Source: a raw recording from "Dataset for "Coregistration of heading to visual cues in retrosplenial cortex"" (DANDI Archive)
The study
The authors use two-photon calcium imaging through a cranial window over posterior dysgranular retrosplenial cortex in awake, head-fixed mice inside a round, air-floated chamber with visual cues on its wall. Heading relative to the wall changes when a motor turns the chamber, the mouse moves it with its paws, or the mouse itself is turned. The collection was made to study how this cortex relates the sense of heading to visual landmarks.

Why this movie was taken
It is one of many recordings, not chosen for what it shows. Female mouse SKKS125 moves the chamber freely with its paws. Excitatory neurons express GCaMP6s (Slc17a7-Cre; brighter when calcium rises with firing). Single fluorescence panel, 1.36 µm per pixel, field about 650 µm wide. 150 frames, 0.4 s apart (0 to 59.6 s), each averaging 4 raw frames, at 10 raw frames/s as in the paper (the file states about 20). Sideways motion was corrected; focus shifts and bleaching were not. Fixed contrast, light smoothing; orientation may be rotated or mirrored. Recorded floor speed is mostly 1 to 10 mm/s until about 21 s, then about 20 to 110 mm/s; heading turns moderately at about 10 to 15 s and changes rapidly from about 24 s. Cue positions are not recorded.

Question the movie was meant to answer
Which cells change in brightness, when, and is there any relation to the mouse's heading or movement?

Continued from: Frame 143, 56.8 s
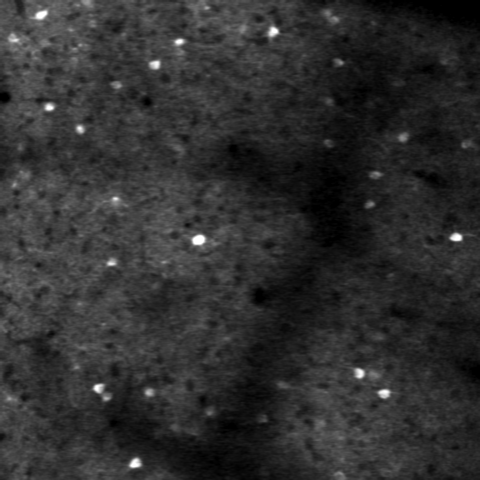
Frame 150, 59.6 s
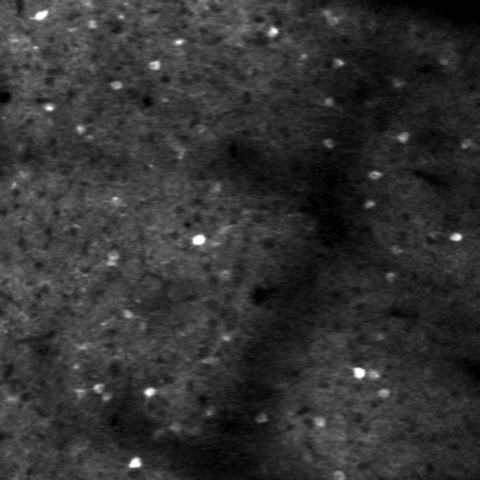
By the end of the recording, a burst beyond the lower vessel shadow has probably run its course: the lower soma of that group, which rose at 56.4 s, halves by 59.6 s, as GCaMP6s would once spiking slows. The left-hand soma of the pair above it instead brightens by 58.4 s, so there is still no common local drive. The triangular lower-left soma also fades. A soma to its side brightens at 58.0 s, sags and is strongest at 59.6 s, but it swings with the surrounding rings, so this is mainly focal.

In the left-hand area, the soma that was bright earlier, just above the dimming one, returns in a single step at 58.4 s as a nucleus-excluding ring and persists. The unlabelled pattern around it is unchanged across that step, so a new burst is more likely than drift into focus. Rings and neurites build from 57.6 s and crowd in at 59.6 s. Somata beyond the upper shadow reappear with them, supporting a focal reading of their shared dimming.

Overall, neurons change selectively and at staggered times during slow and fast movement. During the rapid turning the recorded headings recur, but the set of rising cells is no more alike at similar headings than at different ones. One minute with drifting depth and a slow sensor could still hide a small tuned group, and unknown cue positions leave landmarks untested.

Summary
Excitatory retrosplenial neurons admit calcium when they spike, and cytoplasmic GCaMP6s reports it with a decay of a second or more. Activity was sparse and staggered. During slow floor movement (0 to 21 s), individual somata rose and faded independently, most cleanly one beyond the vessel shadow at 5.2 to 5.6 s and a multipolar neuron at the lower vessel shadow from 17.6 s. Around the speed-up, that neuron and one at the lower left brightened again (21.2 to 21.6 s) before the tissue moved. During rapid turning, firing probably kept passing between cells: a central soma at 34.8 s, one beyond the shadow at 35.2 s, the multipolar neuron again at 42.0 s, another beyond the shadow at 47.2 s and a far-edge soma at 53.6 s. There was no convincing network-wide response. The tissue changed depth in lasting steps near 10, 23, 28.4 and 40.5 s, with partial returns between, and rocked about every two seconds after 40 s. The soma below the left-hand group came up with the steps at 10 and 23 s, so those appearances may be focal.

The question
The movie answers this partly. The best responders are those that changed while the unlabelled pattern around them held, listed above. Brightening with the moderate turn, and at 22.8 to 23.2 s, coincided with depth steps and cannot be credited to turning or effort. The heading log shows headings recurring from 28 s on, but the cells rising at similar headings (within 35°) were no more alike than at different ones, in a test that would have detected strong tuning in roughly a tenth to a quarter of the cells. Classic head-direction cells were about 10% of retrosplenial neurons in freely moving mice (PMC8823706), so a weaker or smaller tuned group is not excluded. Several somata stayed bright through more than one full turn, which argues against sharp tuning in them, though their signals are clipped. Turning speed is hard to test too: angular-velocity coding there depends on vestibular input (PMC8823706), which a head-fixed mouse moving the chamber largely lacks.

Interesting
1. The cells bright before and after 28.4 s are largely different sets. Many late ones show no trace in any earlier frame and all appear at one step, together with a changed pattern of unlabelled spots, so a lasting depth shift is the main cause. I am confident of this. A recording of the same mouse sitting still also drifted, so movement is not required, though it may cause the abrupt steps. A static red label with depth correction would recover the true firing.

2. The right central soma swells and shrinks with the two-second depth rocking, while its left neighbour does not and stays bright from 47.2 s. Their joint brightening at 40.8 s is therefore partly focal. The rocking probably follows paw strokes; confidence is moderate, and imaging paws and depth together would test it.

3. The multipolar neuron's three onsets (17.6, 21.6 and 42.0 s) all fell at recorded headings of about 175 to 210°, but later passes near 47, 52.5 and 55.5 s brought none. It may prefer a heading only in some states, or the match may be chance. Confidence is low; slower repeated turns in a stable plane would test it.

